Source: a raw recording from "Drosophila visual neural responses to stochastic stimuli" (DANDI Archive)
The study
The authors alter ion channel expression in single neuron types of the fly's motion-detection circuit and ask how the timing of excitatory and inhibitory inputs sets the speed tuning of the direction-selective T4 and T5 cells.

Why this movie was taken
It is one of many recordings, from control and manipulated flies, made to measure how input neurons respond to visual stimuli. Nobody chose it for what it shows; it may be uneventful. A living female Drosophila expresses a dominant-negative Shaker potassium channel in Mi1, a medulla neuron that excites T4. Mi1 also carries GCaMP6f, brighter when calcium rises. One two-photon fluorescence panel (930 nm excitation) in the optic lobe; structures are not labelled. The session used visual stimuli, but what was shown and when is not stored; stripes or uniform flicker are probably stray stimulus light. The clip lasts 59.69 s, 195 frames about 0.31 s apart, assuming 13 Hz (the series header says 3 Hz). Four raw frames are averaged into each, blurring faster changes. Frames appear already motion-corrected, which can leave black margins and jumps; bleaching is uncorrected. Contrast is fixed within this movie; scale unknown; orientation may be rotated or mirrored.

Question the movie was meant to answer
How does calcium in Mi1 neurons carrying this channel manipulation behave over time during visual stimulation?

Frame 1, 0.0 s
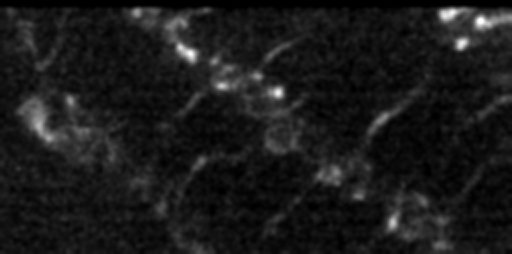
Mi1 neurons repeat once per column across the medulla, each sending a neurite inward through the layers, with arbors known from other work in layers M1, M5 and M9/10. Light increments inhibit L1, reducing its release of glutamate. This relieves Mi1 of inhibition through glutamate-gated chloride channels, so Mi1 depolarises, calcium enters and acetylcholine excites T4 dendrites. Shaker normally carries a fast, inactivating potassium current that can curb and speed voltage changes. The dominant-negative subunit should weaken that current, so the recording asks whether Mi1 calcium signals become larger or change their time course, although GCaMP6f and frame averaging will blunt fast differences.

Here, Mi1 processes form clusters of bright varicosities and fainter tufts along an oblique band, probably one arbor layer, while thin neurites run roughly across it, as columnar axons would. The close-up shows compact varicosities far brighter than the connecting neurites, next to a dim ring that could be an arbor encircling a column or a cell body with a dark nucleus. Brightness already differs between neighbouring clusters, but one frame cannot separate higher calcium from more indicator, more membrane or better focus. The neurons' resting level, and whether a stimulus is already on, remain unknown.

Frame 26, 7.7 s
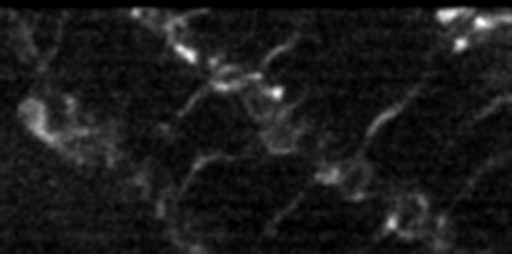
One Mi1 arbor fires a brief calcium transient early in these 7.7 s, while the others hold near one level. At 2.8 s the cup-shaped arbor midway along the band, just beyond the round bright varicosity, roughly doubles in brightness within one averaged frame; by 3.1 s it is falling and by 3.4 s it is back at rest. The varicosities beside it do not follow, so depolarisation and calcium entry in a single column's cell is likelier than a focus or light change. Faint stripes, probably stray stimulus light, stop by 1.5 s and return at 6.5 s. Neither switch coincides with the transient, which may be spontaneous or driven by local input that leaves no trace here.

In other work Mi1 calcium answers a 5 s light step with a peak that settles onto a plateau within about 2 s [PMC6845231], so a sustained response should survive this averaging. None appears when the stripes return, and weakened Shaker current is not accompanied by large, sustained calcium swings here.

Otherwise the outline of the fine processes changes. A neurite becomes traceable up to a varicose cluster, with another segment leaving on the opposite side, which supports columnar axons crossing an arbor layer. Such shifts without matching brightening of the varicosities probably reflect slight brain movement through the focal plane, rather than calcium or growth.

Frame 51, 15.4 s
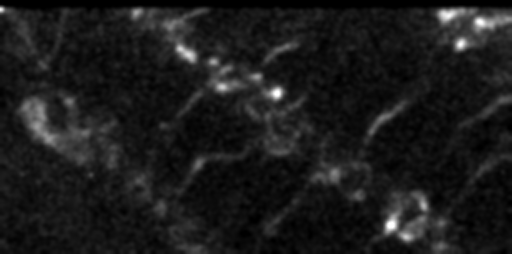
One Mi1 arbor builds up through a series of calcium rises that its neighbours do not share. The varicosities around one column-encircling ring, toward one end of the arbor band, brighten together briefly at 8.0 s, again at 10.8 to 11.1 s, and most strongly at 12.9 s, when a short stretch of attached neurite stands out as well. By 14.2 s they have fallen most of the way back, and by 15.4 s they are rising once more. The ring keeps its outline and adjacent clusters stay steady, which favours calcium over movement through focus.

Joint brightening suggests depolarisation spreading through one cell's arbor and opening voltage-gated calcium channels. Mi1 receptive fields are known to span roughly one column, so a local light increment acting through L1 could do this, as could spontaneous activity. The first two rises fall while the faint stripes are present (until 11.1 s) and the largest after they have gone, so the arbor's activity does not simply follow that light. The return within about 1.3 s of the largest rise shows that this neuron can still end a calcium rise despite the weakened Shaker current; without a control, its size and speed cannot be attributed to the manipulation.

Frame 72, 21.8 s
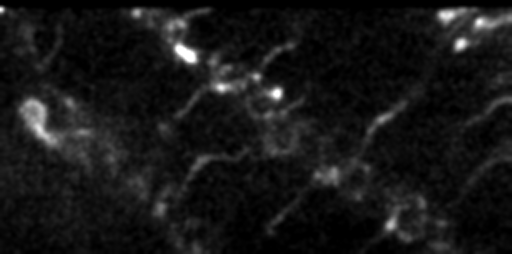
The ring-shaped Mi1 arbor peaks in another calcium rise at 15.7 s and then ends it: its varicosities are still bright at 16.6 s, are clearly dimmer by 17.5 s and stay low through 21.8 s. This rise outlasts the sharp one at 12.9 s, probably because depolarisation was prolonged or repeated. Calcium pumps and exchangers then presumably clear the calcium once entry slows, so weakened Shaker current does not lock this neuron in a high-calcium state.

Near the opposite end of the arbor band, an elongated varicosity brightens twice: at 20.0 to 20.3 s, and again by 21.8 s, while the nearby round varicosity gains little. A hooked process in the separate, more diffuse arbor band rises at 20.3 and 21.8 s too. Repeated pairing suggests either one cell's arbors in two layers or two cells sharing input; no path between them can be traced. The first rise comes while faint stripes are present and the second just after they vanish at 21.5 s, so added light or a single display change cannot explain both. Separate timing across arbors fits column-by-column input, but spontaneous activity remains possible.

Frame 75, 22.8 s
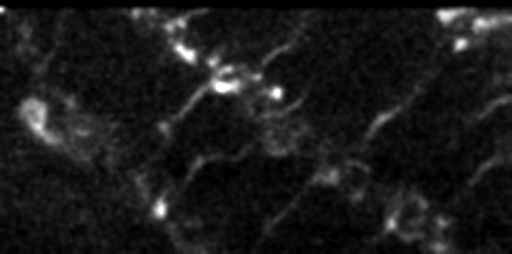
A second Mi1 neuron now fires off its own calcium transient. Between 22.5 and 22.8 s, the cluster midway along the near part of the arbor band brightens sharply, together with its upper rim, an adjoining small varicosity and the neurite leaving it. The next round varicosity and a parallel neurite stay nearly steady, so a general focus shift or added light is unlikely. The rise within one averaged frame suggests rapid depolarisation and calcium entry.

A varicosity in the more diffuse arbor band brightens in the same frame. It may be a deeper arbor of this cell, since one Mi1 neuron is known to arborise in several layers, but the connecting path is not continuous in this plane.

The elongated varicosity stays bright through 22.5 s and dims by 22.8 s. That persistence supports calcium over a momentary focus change and shows that neighbouring arbors can be out of phase, as expected from column-by-column input or spontaneous activity.

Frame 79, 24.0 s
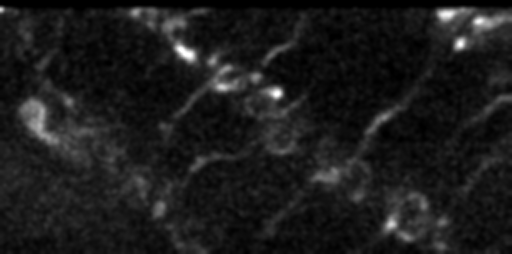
The second active Mi1 neuron is ending its transient in steps. The midway cluster loses nearly half its rise between 22.8 and 23.1 s, recovers slightly at 23.7 s together with its outgoing neurite, then drops clearly by 24.0 s, while the adjacent round varicosity stays bright. That contrast argues against bleaching or a general light change. Calcium entry has probably slowed, with a brief renewal before the membrane repolarises, letting pumps and exchangers catch up; GCaMP6f unbinding also shapes this decay. Mi1 can therefore still recover within little more than a second despite the weakened Shaker current, although repolarisation itself is not measured.

The varicosity in the diffuse band fades on almost the same course at first, without a clear rebound. A small swelling beyond the visible end of the midway cell's neurite also brightened with the cluster and fades with it. A bent neurite does point from the varicosity toward the cup-shaped arbor of another column, but that arbor stays quiet throughout. Shared activity thus favours the midway cell as the varicosity's owner, though neighbouring columns active together are not excluded.

The ring arbor near the band's end brightens modestly and briefly at 23.4 s.

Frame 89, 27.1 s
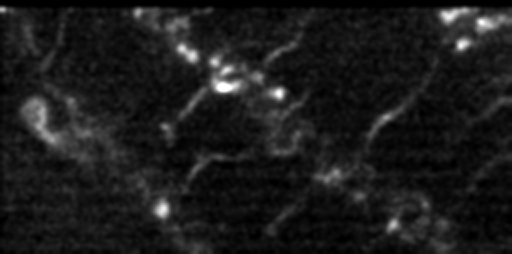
The Mi1 neuron with the midway cluster is active again, about 4 s after its previous transient. Its cluster stays well below that peak from 24.6 s, edging up from 25.5 to 26.8 s, then by 27.1 s the cluster, upper rim, small adjoining varicosity and outgoing neurite brighten together. The next round varicosity hardly changes, so depolarisation opening calcium channels within one cell is likelier than a focus or light change. The neuron was evidently ready to respond again despite the weakened Shaker current.

The diffuse-band varicosity jumps in the same frame, with the swelling beyond the outgoing neurite, while the cup-shaped arbor on the bent neurite does not brighten. This second pairing strengthens the idea that the varicosity is a deeper arbor of the midway cell, although two neighbours sharing input remain possible.

The elongated varicosity, bright from 24.0 to 24.9 s and again at 25.8 to 26.2 s, now dims into two beads as its neighbour rises, and the hooked process fades with it. Opposite changes in nearby arbors suggest separate column inputs. Faint stripes return at 26.5 s, just before the new rise, but the previous transient began without them, so a light trigger is not established.

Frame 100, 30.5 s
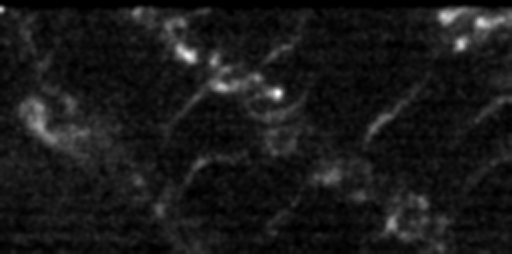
The midway Mi1 neuron holds its second calcium rise longer than its first: the cluster peaks at 27.4 s, eases down but stays elevated through 30.2 s, then falls clearly by 30.5 s along with its outgoing neurite. The adjacent round varicosity stays bright, so bleaching or a general light change cannot explain the fall. Depolarisation was probably prolonged or renewed, keeping calcium entry near balance with extrusion until the membrane repolarised.

The diffuse-band varicosity loses more of its rise early: nearly half by 27.7 s, against about a fifth in the cluster. It then keeps a small residual signal and reaches its floor with the cluster around 30.5 s. If one cell owns both, its arbors must differ in calcium entry, buffering or clearance. At 29.2 s a bent neurite can be followed almost from this varicosity to the cup-shaped arbor, but that arbor has not brightened with it, so the path alone does not make the neighbour its owner.

The elongated varicosity stays low throughout, so its cell does not share the prolonged activity of its neighbour.

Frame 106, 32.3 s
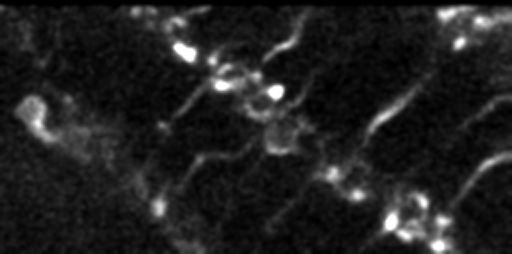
Mi1 neurons across several columns now switch from a quiet spell to a nearly simultaneous calcium rise. From 30.8 to 32.0 s the near band's arbors stay low with only small flicker; by 32.3 s the ring arbor near its end brightens most, together with the pair of varicosities beside it, the elongated and round varicosities, the midway cluster and several columnar neurites. The diffuse-band varicosity and the cup-shaped arbor rise too, and the far-corner clusters gain slightly.

Such synchrony differs from the earlier column-by-column events. A light increment covering many columns, relayed through L1, could depolarise these neurons together, but the faint stripes that come and go about every 10 s stopped around 31.4 s, and their earlier disappearances were not followed by any shared rise. A shared spontaneous or state-related drive is therefore at least as likely. The rise starts within one averaged frame, so its true onset speed, and any effect of weakened Shaker current, stays hidden.

The background does not brighten and the bent neurite keeps its brightness and outline, which argues against added light, a general gain in fluorescence or a large focus shift.

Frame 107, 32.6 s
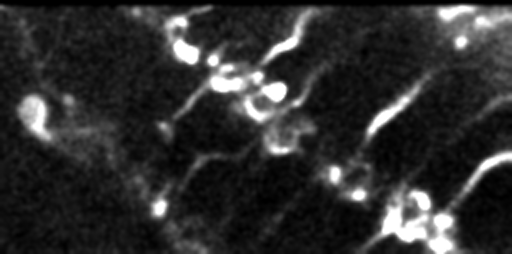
The Mi1 neurons carry their shared calcium rise well beyond its start. By 32.6 s the midway cluster has filled out into a continuous bright arbor, the rim below the round varicosity has brightened strongly, and the ring arbor near the band's end, the paired varicosities, the cup-shaped arbor and the elongated varicosity have all gained further. Calcium entry therefore probably still outpaces extrusion, although GCaMP6f's own rise time also stretches this phase and display saturation hides the peaks.

Several thick columnar neurites brighten along their visible lengths together with the arbors. Depolarisation spreading through each neuron and opening calcium channels along it would explain this better than calcium diffusing out of varicosities within 0.3 s.

The hooked process in the diffuse band also brightens, and even the far-corner clusters now join, though proportionally less than the near band. The bent neurite changes little and the background not at all, so neither a general gain in light nor a large focus shift explains the rise. A drive shared by every column in view is needed. A wide light increment could supply it, but the stripes are absent now, and a signal from within the fly is as plausible.

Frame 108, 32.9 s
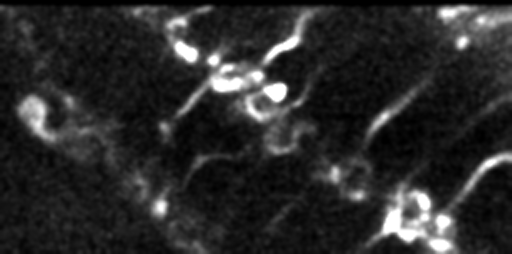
The Mi1 neurons' shared calcium rise has turned over and is falling, at different speeds in different arbors. Between 32.6 and 32.9 s the cup-shaped arbor loses about two thirds of its rise, while the paired varicosities and the columnar neurite leading toward them lose about half, consistent with individual cells repolarising and their calcium entry slowing. The hooked process in the diffuse band fades by about a third, and the small ring next to the round varicosity dims only a little. The midway cluster, round varicosity and ring arbor near the band's end remain bright, though saturation could hide early decline there.

A fall this large within about 0.3 s leaves little room beyond indicator unbinding and frame averaging, so pumps and exchangers probably clear calcium promptly once entry slows. Weakened Shaker current evidently does not prevent that here.

The far-corner clusters, which joined the rise, fall back too. The bent neurite keeps its brightness and outline, which argues against a uniform loss of signal or a focus shift as the cause.

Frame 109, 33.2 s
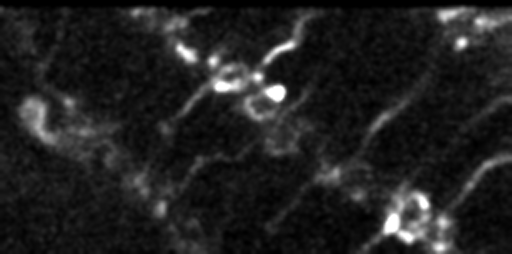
The Mi1 neurons' shared calcium rise is now collapsing in most near-band arbors. By 33.2 s the midway cluster has thinned from a filled arbor to a ring with one bright rim, and its outgoing neurite, the elongated varicosity, the small ring beside the round varicosity and the ring arbor near the band's end have all dimmed. Light-driven or spontaneous depolarisation has probably ended, so calcium channels close and extrusion dominates. The cells differ in how far they have come: the cup-shaped arbor is back at rest and the paired varicosities nearly so, about 0.9 s after onset, whereas the midway cluster, round varicosity and ring arbor still hold more than half of their rise. The round varicosity still partly saturates, so its decline is understated.

Several fine neurites, including one entering a small near-band cluster, become easier to follow while the bright arbors fade, and the tissue shifts slightly, so movement may add to some of the loss.

The diffuse-band varicosity and the swelling beyond the midway cell's neurite keep falling together. The bent neurite now runs almost from that varicosity to the faint cup-shaped arbor, but the cup recovered sooner, so their calcium does not move as one.

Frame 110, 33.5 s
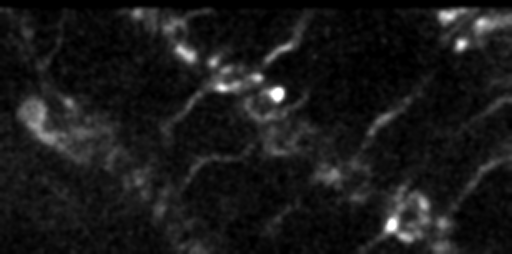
The Mi1 neurons are still coming down from their shared calcium rise, and the decline now shows even in the round varicosity, whose saturated core shrinks by 33.5 s. The midway cluster breaks into a few dimmer varicosities, while the elongated varicosity, the thick columnar neurites and the ring arbor near the band's end also lose brightness. The diffuse-band varicosity fades almost into its surroundings. With calcium entry probably reduced after repolarisation, extrusion and GCaMP6f unbinding set this tail, which has lasted about 0.9 s since the brightest frame. Its length cannot be assigned to weakened Shaker current without a control.

The far-corner clusters are back near the brightness they had before the rise and the bent neurite remains traceable, so bleaching or dimmer excitation is unlikely. Slight movement still alters what is visible: the small ring's lower rim now appears to continue into a neurite that had seemed separate, whereas the thin neurite below the small near-band cluster breaks up. That apparent continuity suggests an axon joining its column arbor rather than new growth.

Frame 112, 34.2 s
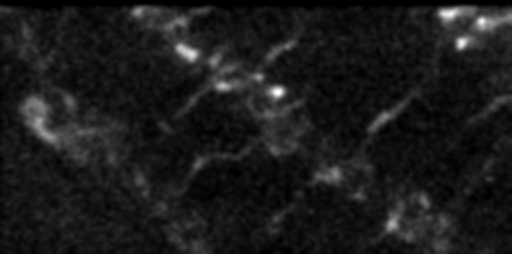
The ring-arbor Mi1 neuron near the band's end is among the last to give up the shared calcium rise, together with the round varicosity, and it does so unevenly. Between 33.5 and 33.8 s its rim dims while its brightest varicosity stays strong; by 34.2 s that varicosity has dropped too and the ring is reduced to faint patches. Calcium entry has probably largely stopped, with extrusion and indicator unbinding removing the remaining signal. Recovery in the slowest arbors is therefore almost complete about 1.9 s after the first rise, though whether weakened Shaker current has lengthened or shortened this cannot be told here.

The thick neurite nearest the ring arbor returns to its faint resting level and looks broken, while the parallel neurites stay traceable. The midway cluster and round varicosity also keep dimming, whereas the elongated varicosity recovers slightly and the far-corner clusters stay bright, arguing against bleaching. The bent neurite now reaches the cup-shaped arbor, strengthening its own assignment to that column.

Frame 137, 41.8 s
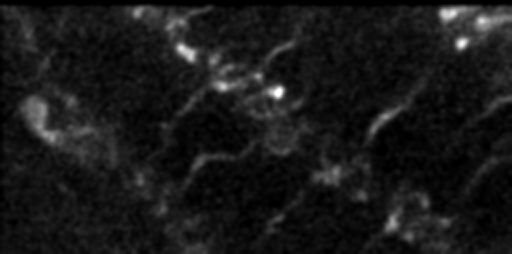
The Mi1 neurons return mostly to a low-calcium state after the shared rise, with two local events in between. The ring arbor near the band's end stays mostly dim apart from small flickers, so the population does not re-enter synchronous activity, despite the weakened Shaker current.

The midway cluster fires sharply at 35.1 s, together with its small adjoining varicosity, and has lost most of the rise by 35.4 s. It brightens again at 39.4 s and is low by 40.6 s. Brief depolarisation and calcium entry is likely; the ring near the band's end does not take part.

The diffuse-band varicosity rises and falls with the cluster both times, the third and fourth local pairings, and the swelling beyond the outgoing neurite joins at 35.1 s. The cup-shaped arbor on the bent neurite does not brighten, so I now favour the midway cell as the varicosity's owner. Faint stripes run from 36.3 to about 41.2 s; the first event comes without them and the second during them, so neither is tied to that light.

The round varicosity and the columnar neurite on its outer side drift brighter from about 38 s, perhaps a slow rise in resting calcium, though gradual movement of the plane could do the same.

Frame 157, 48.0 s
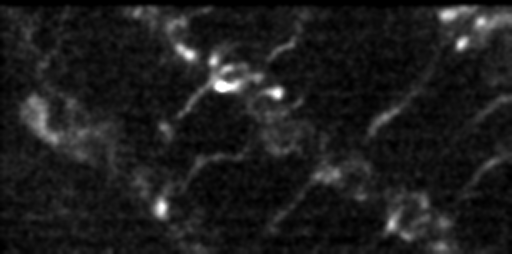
The midway Mi1 neuron breaks several quiet seconds with another strong, local calcium transient. Its cluster stays low through 47.7 s, then by 48.0 s the lower rim saturates while the upper rim, small adjoining varicosity and outgoing neurite brighten too. The elongated varicosity holds steady, the round varicosity only flickers and the ring arbor near the band's end gains little, so depolarisation and calcium entry in one cell is likelier than added light or a focus shift. The weakened Shaker current still permits quiet baselines between events.

The diffuse-band varicosity flares strongly, its fifth clear local pairing with this cluster. The small swelling just beyond the visible end of the outgoing neurite brightens as well, whereas the cup-shaped arbor on the bent neurite does not. I therefore favour the midway cell as the varicosity's owner, with the swelling probably part of its path inward, although the last stretch remains untraced. Faint stripes return at 46.5 s, 1.5 s before the rise, but earlier transients of this cell began with and without them, so a light trigger is not supported.

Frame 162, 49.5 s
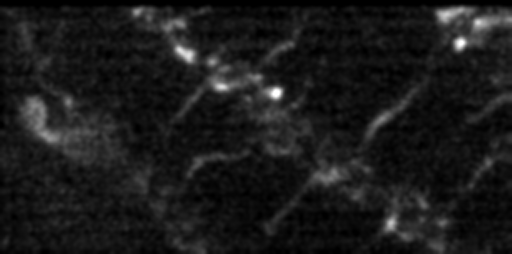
The midway Mi1 neuron completes its transient, and calcium clears sooner toward its presumed inward end. The cluster and outgoing neurite peak at 48.3 s and fade gradually through 49.5 s, whereas the diffuse-band varicosity is already dimmer at 48.6 s and almost gone by 49.2 s. Calcium entry probably stops as the membrane repolarises. The varicosity may then extrude calcium faster or have admitted less, though saturation hides the cluster's true peak. The steady round varicosity and bent neurite argue against bleaching or lost light.

At the peak, the outgoing neurite nearly joins the swelling beyond it, and the two then fade with the cluster. This supports one inward path, though its link to the varicosity is still unseen.

The ring arbor near the band's end brightens sharply at 48.3 s and returns by 48.6 s. This neighbour therefore also recovers within a frame or so despite weakened Shaker current. Its separate, briefer rise suggests its own column's input, or spontaneous depolarisation.

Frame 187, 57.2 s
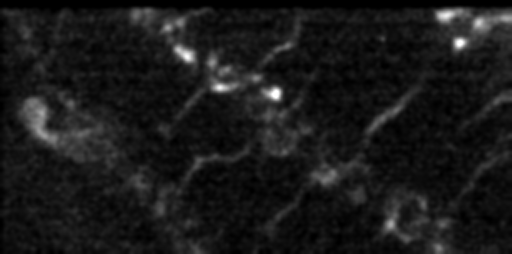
The Mi1 neurons sit in a low-calcium state: no arbor repeats the strong transients recorded earlier. Only small rises break the calm: the elongated varicosity brightens at 50.5 to 50.8 s, and the midway cluster gains a little at 52.0 to 52.3 s. The ring arbor near the band's end stays near baseline, and the round varicosity reaches a high level around 53 to 55 s before easing back, perhaps because its resting calcium drifts or the plane moves slightly. Weakened Shaker current therefore does not force continuous activity.

The small ring below the round varicosity becomes clearer around 52.0 to 53.5 s and fades again without any marked brightening of its own, so slight movement through focus is likelier than calcium. By 57.2 s the midway cell's outgoing neurite reaches the swelling beyond it while the cluster is quiet, supporting a real anatomical connection. The bent neurite also runs close to the diffuse-band varicosity, so the anatomy is unsettled, although shared activity favours the midway cell.

The faint stripes stop by about 51.4 s and return at 56.3 s without any arbor answering either change, so the calm spans both states of that light.

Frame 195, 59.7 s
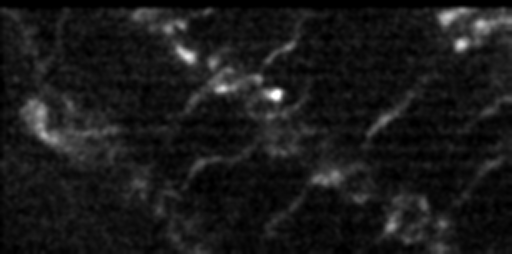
The Mi1 neurons end the recording in the same low-calcium state: no arbor produces a transient above flicker from 57.2 to 59.7 s. The midway cluster's lower rim holds steady, and the ring arbor near the band's end stays dim, as does the diffuse-band varicosity. Resting calcium entry and extrusion are probably near balance, so cells with weakened Shaker current can hold a quiet baseline for seconds between events. The faint stripes are present through this spell, so whatever they report does not drive these arbors now.

At 59.7 s a continuous process seems to join the midway cluster to the small varicosity lying between it and the round one, and the neurite on the outer side comes close to that varicosity. This could be one columnar axon arriving there, arborising and leaving inward. Yet that small varicosity did not clearly brighten in the midway cell's local transients, unlike the one on the cluster's other side, so it may equally belong to a neighbour touching the cluster. The small ring beneath the round varicosity again meets its own neurite, without any calcium rise.

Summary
Mi1 neurons repeat column by column. Known circuitry has light increments inhibit L1, relieving Mi1 mainly of glutamatergic inhibition, with GABA receptors also needed for full ON responses [PMC6845231]; depolarised Mi1 then admits calcium and excites T4. Here, mostly low calcium was interrupted by local transients and one shared rise.

The cup-shaped arbor fired once alone at 2.8 s. The ring arbor near the band's end rose at 8.0, 11.1, 12.9 (strongest) and 15.7 s. The elongated varicosity rose at 20.0–20.3, 21.8–22.5 and, less strongly, 24.0–26.2 s. The midway cluster fired at 22.8, 27.1, 35.1, 39.4 and 48.0 s, usually while its neighbours held steady, which favours separate column inputs or spontaneous activity over a general light change. At 32.3 s all the near-band arbors, their neurites and, more weakly, the far-corner clusters brightened together. They were brightest at 32.6 s, and half the rise was gone after about 0.25 s in the cup but about 1 s in the ring and round varicosity. A neurite that did not respond kept its brightness and outline at the peak, so focus shift is a minor factor. Activity was low from 49.2 s to the end apart from small rises. Falling calcium presumably reflects repolarisation, closing calcium channels and extrusion.

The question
Partly. Mi1 neurons carrying the dominant-negative Shaker subunit show quiet baselines lasting seconds, local transients in single columns and one multi-column rise (32.3–34.2 s). Most rise within one or two averaged frames and decay over roughly 0.3–3 s, so these cells can recover and respond repeatedly, with no locked high-calcium state.

Stimulus timing is not stored, but the faint stripes, probably stray stimulus light, come and go about every 10 s: roughly 5 s on, 5 s off. Activity here does not follow them. Midway transients begin in both states, the shared rise starts about 1 s after the stripes stop in one cycle only, and nothing answers the last two switches. In other recordings of this dataset arbors do follow the same cycle: clearly in one control fly, weakly in another, and clearly in two recordings with the Shaker manipulation, one of them from this same fly. So the manipulation does not abolish such responses, and the absence here more likely reflects where these columns look or what was shown. Most events in this clip are therefore probably spontaneous or driven by something the stripes do not mark, though responses to unseen stimuli remain possible. Amplitude and kinetics cannot be assigned to the manipulation, since no control here shows comparable events under a known stimulus; averaging, GCaMP6f kinetics and saturation hide fast differences.

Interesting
1. The diffuse-band varicosity fires with the midway cluster in all five local events, as does the swelling along the likely path in most of them, while the cup-shaped arbor on the bent neurite stays quiet. One cell with arbors in two layers is the likeliest reading, though the last stretch is untraced. The varicosity fades sooner in two of the five events (27.4 and 48.0 s) and together with the cluster in the others, so any difference in clearance is inconsistent, and saturation may contribute. The elongated varicosity and the hooked process pair in a similar way. Single-cell labelling with fast imaging of both layers would test this.

2. One shared rise stands among mostly local events and is not repeated at the same point of any other stripe cycle. It could be wide-field input or a behavioural-state signal. I am confident of the calcium rise but unsure of its cause. Logged stimuli, recordings in darkness and behavioural tracking would separate these.

3. The round varicosity stays bright while neighbours are quiet, and it and the neurite on its outer side drift about a fifth to a third brighter after about 38 s, while some far-corner clusters fade. Slowly rising resting calcium is possible, but gradual movement of the plane could do the same, and its starting brightness may simply be more indicator. Ratiometric or lifetime calcium imaging in manipulated and control flies could show whether Shaker affects resting calcium.

